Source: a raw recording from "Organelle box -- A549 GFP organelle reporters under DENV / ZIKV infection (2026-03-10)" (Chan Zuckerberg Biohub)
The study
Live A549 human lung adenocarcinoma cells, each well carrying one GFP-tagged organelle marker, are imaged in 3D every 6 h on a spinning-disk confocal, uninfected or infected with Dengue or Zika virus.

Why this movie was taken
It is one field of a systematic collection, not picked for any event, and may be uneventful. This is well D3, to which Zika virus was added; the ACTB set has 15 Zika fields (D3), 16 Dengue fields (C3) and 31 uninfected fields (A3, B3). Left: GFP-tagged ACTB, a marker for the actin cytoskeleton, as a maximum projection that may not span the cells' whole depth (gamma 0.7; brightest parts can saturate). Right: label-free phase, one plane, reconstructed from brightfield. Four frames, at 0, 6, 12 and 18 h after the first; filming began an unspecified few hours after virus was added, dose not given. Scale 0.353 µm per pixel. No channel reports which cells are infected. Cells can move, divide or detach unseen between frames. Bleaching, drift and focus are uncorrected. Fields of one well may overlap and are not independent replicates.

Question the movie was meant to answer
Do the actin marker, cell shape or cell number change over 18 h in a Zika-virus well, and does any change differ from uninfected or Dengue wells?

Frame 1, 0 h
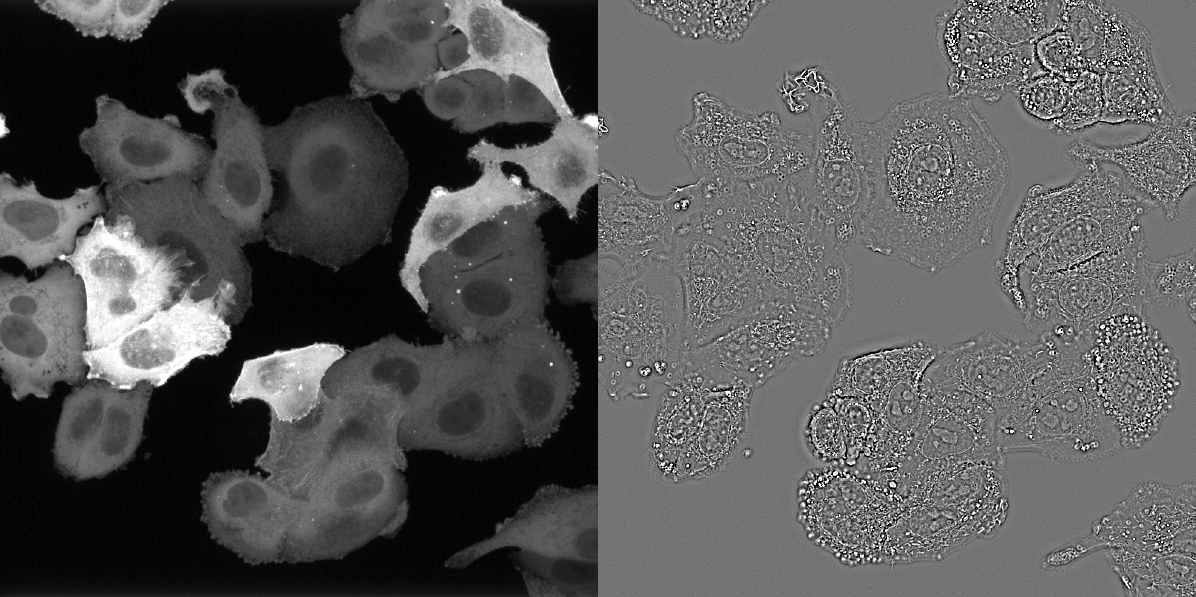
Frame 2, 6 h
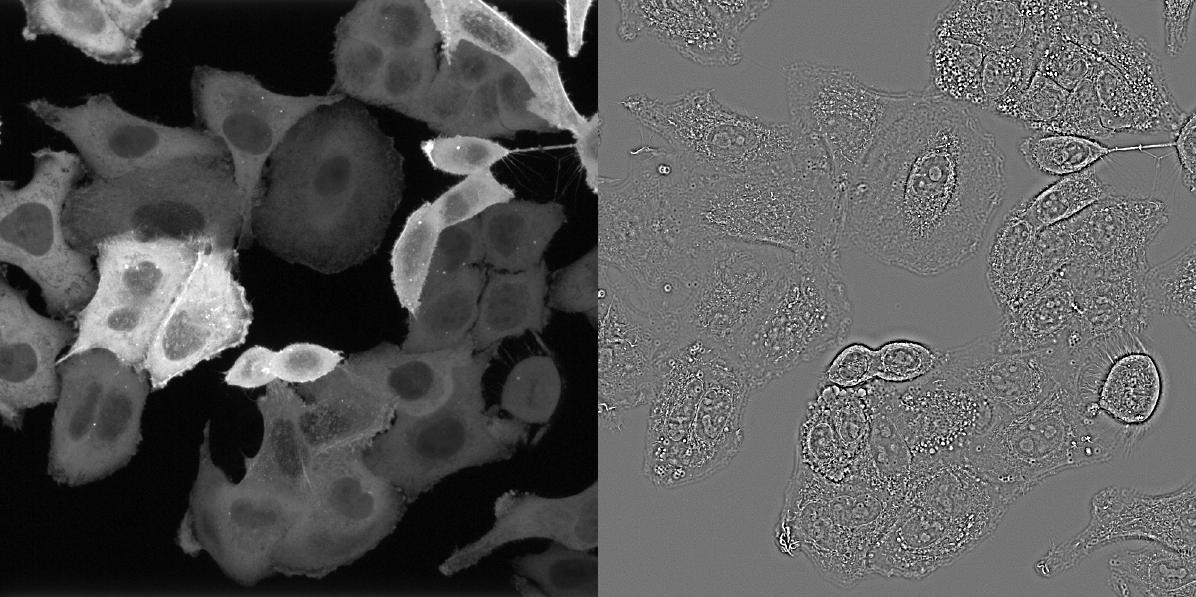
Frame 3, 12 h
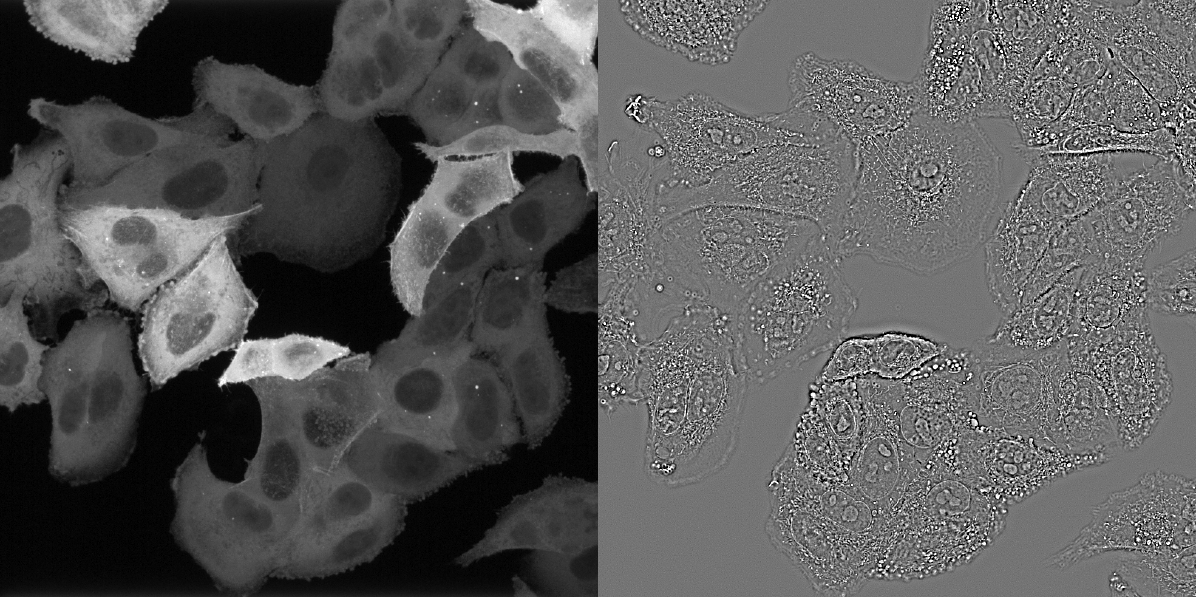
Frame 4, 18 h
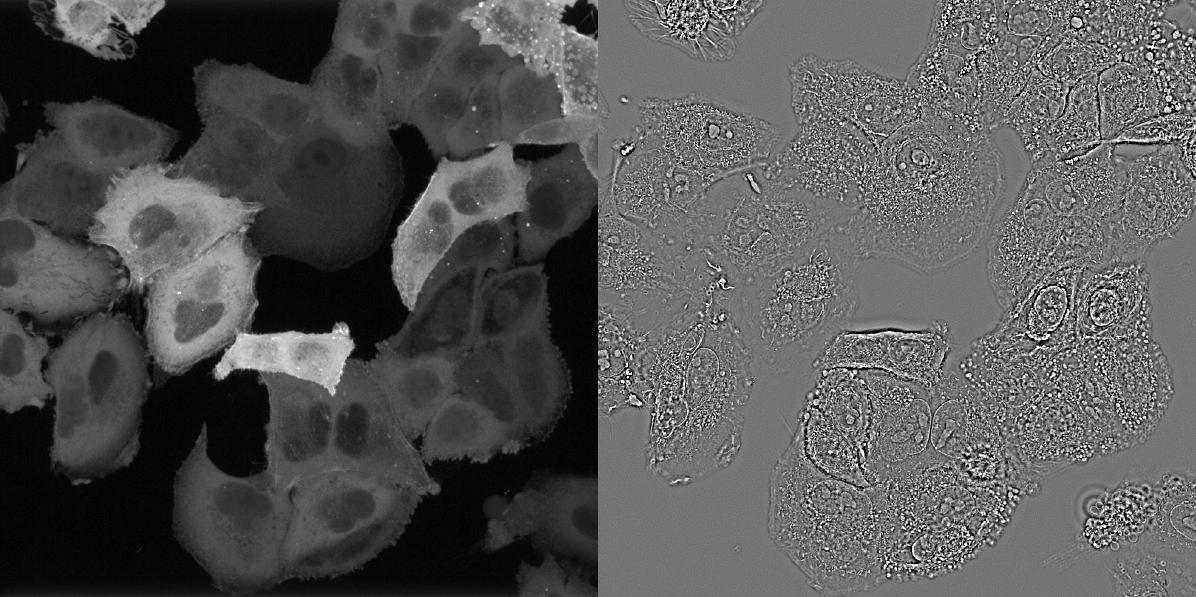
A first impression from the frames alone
Two adjacent, probably related cells gain actin-poor perinuclear zones in the same interval. Seen: at 12 h tagged actin reaches the nuclei. At 18 h a wide zone around each nucleus excludes it, actin remains along the edges and shared junction, and both nuclei are sharply outlined in phase. Known: flaviviruses gather ER around the nucleus, and Zika can swell ER into vacuoles. Inference: expanded ER, early vacuoles or a viral compartment displaces cytosol. The paired timing suggests either an inherited state (infection before or during the mother's division) or local spread between neighbours. Stress swelling or a thinner perinuclear region is also possible.

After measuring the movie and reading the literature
Two likely sister cells hollow around their nuclei
In a dish given Zika virus, two neighbouring lung cells that probably came from one division both lost tagged actin from a zone around the nucleus within the same six hours; this looks like the internal swelling already known in Zika-infected cells, but infection of these two cells was not tested.

Three tests this claim needs could not be run: a viral or ER stain, a z-stack, and a blinded count over all fields. The two automatic measures tried did not separate the conditions. What follows rests on tracked intensities in one pair and on unblinded viewing elsewhere.

The observation holds in 2 of 32 nuclei marked in this field. One dim cell at 0 h is two by 6 h, with a midbody-like spot between them, so they are probable sisters. At 12 h tagged actin reaches both nuclei. At 18 h a zone around each is depleted while the cortex and shared junction stay bright. The ring's 10th percentile falls 43% and 49%, the nuclei about 20%, and the nuclear outlines sharpen in phase. The nucleus exceeds only the darkest part of the ring, and in a check not its median. The ratio had also risen by 6 h, before any zone. The pair's outline grew 17%, its mean signal fell 30% and its total 18%, against about 10% field dimming, so spreading or thinning contributes.

ZIKV_8 recorded the same cells separately with the same result. That excludes noise, splicing and uneven illumination, but not projection: both are maximum projections of unknown depth. The local, sharp-rimmed zones and the phase change argue against thickness alone.

Elsewhere, ZIKV_7 has three affected cells of 19 marked nuclei. One is grainy at 12 h and filled with distinct dark compartments at 18 h. Another likely sister pair, in ZIKV_8, shows patches at 12 h and is blebbed or shrunken by 18 h. Dengue has one clear cell of 30 and a pair with small vacuoles. Two uninfected fields have 0 of 47 by eye. The change is therefore not Zika-specific here, and its rate is not established with one well per virus.

The best reading, at about 65%, is early virus-associated vacuolation, as described for Zika-infected cells in the nearest paper opened (also). Stress swelling, a compact replication compartment and thinning remain possible. Whether these cells were infected is untested.

The shared timing is seen within a 6 h window. Its cause is untested: two likely sister pairs changed together, but a possible third pair differed in degree, the pair was chosen because it was striking, and divisions were not all counted. What is left as new is small: a negative image of vacuolation in an actin marker, and a hint worth counting that sisters change together.

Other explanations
1) Swelling or stress not due to virus in those cells, about 15%. For: vacuoles have many causes; dying cells in ZIKV_8. Against: 0 of 47 uninfected nuclei.
2) Thinning, overlap or projection effect, about 12%. For: maximum projection of unknown depth; outline area +17%, mean GFP -30%. Against: local zones with sharp rims; nearby pair unaffected; changed phase contrast. The second acquisition does not exclude this, because it is projected too.
3) Compact viral replication compartment or dense ER cluster, about 8%. For: perinuclear site. Against: the zone is broad and irregular, about 359 square micrometres for two cells, though that size overlaps the published 50-300 per compartment, so size does not exclude it.
Pairing: mother infected before division, joint or local exposure, spread, shared cell-cycle state, or chance selection of a striking pair by the first reader.

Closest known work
Nearest opened: PMC6971992 (passages), a review describing time-lapse and electron microscopy (Monel et al. 2017) of extensive ER-derived vacuoles in Zika-infected cells ending in paraptosis-like death. Same: vacuolation after Zika. Differs: no tagged-actin exclusion or sister comparison in the passages read. Left as new: only the negative image in an actin marker and the same-interval change in a likely sister pair.
PMC7508361 (passages): infected myoblasts, vacuolation and less dense ER lumen. Same class; other cell type and method.
PMC10754076 (passages): live Zika ER clusters converging near the nucleus from about 16 h. Same location; images compact ER clusters.
PMC9640912 (passages): live dengue infection in U2OS with rising perinuclear ER signal. Other virus and marker; no sister-cell passage returned.
PMC6039982 (not opened; listing): toxin-treated A549 cells with lineage correlations; other stimulus.
PMC5470047 (Monel et al. 2017): not available, known only through checks.

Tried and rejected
Nucleus-to-ring ratio for 128 hand-marked nuclei at 18 h does not separate conditions: highest values 3.44 and 1.46 (main; the 3.44 lies beside a bright cell), 1.35 (ZIKV_7), 1.21 (Dengue), 1.10 and 1.03 (the two uninfected fields); cell A (1.17-1.18) lies below the top Dengue value and close to the uninfected 1.10. Field medians 0.81, 0.83 (Zika), 0.71 (Dengue), 0.77, 0.64 (uninfected). Edges and neighbours contaminate the ring.
Automatic basin detector flags many gaps and edges at every time shown, including Zika frames before any zone (its output was cut before the uninfected fields), so it gave no test. The field comparison thus rests on unblinded viewing.
ZIKV_8 was not counted as an independent repeat.
"Sisters always match" is not supported: the possible ZIKV_7 daughters differ.

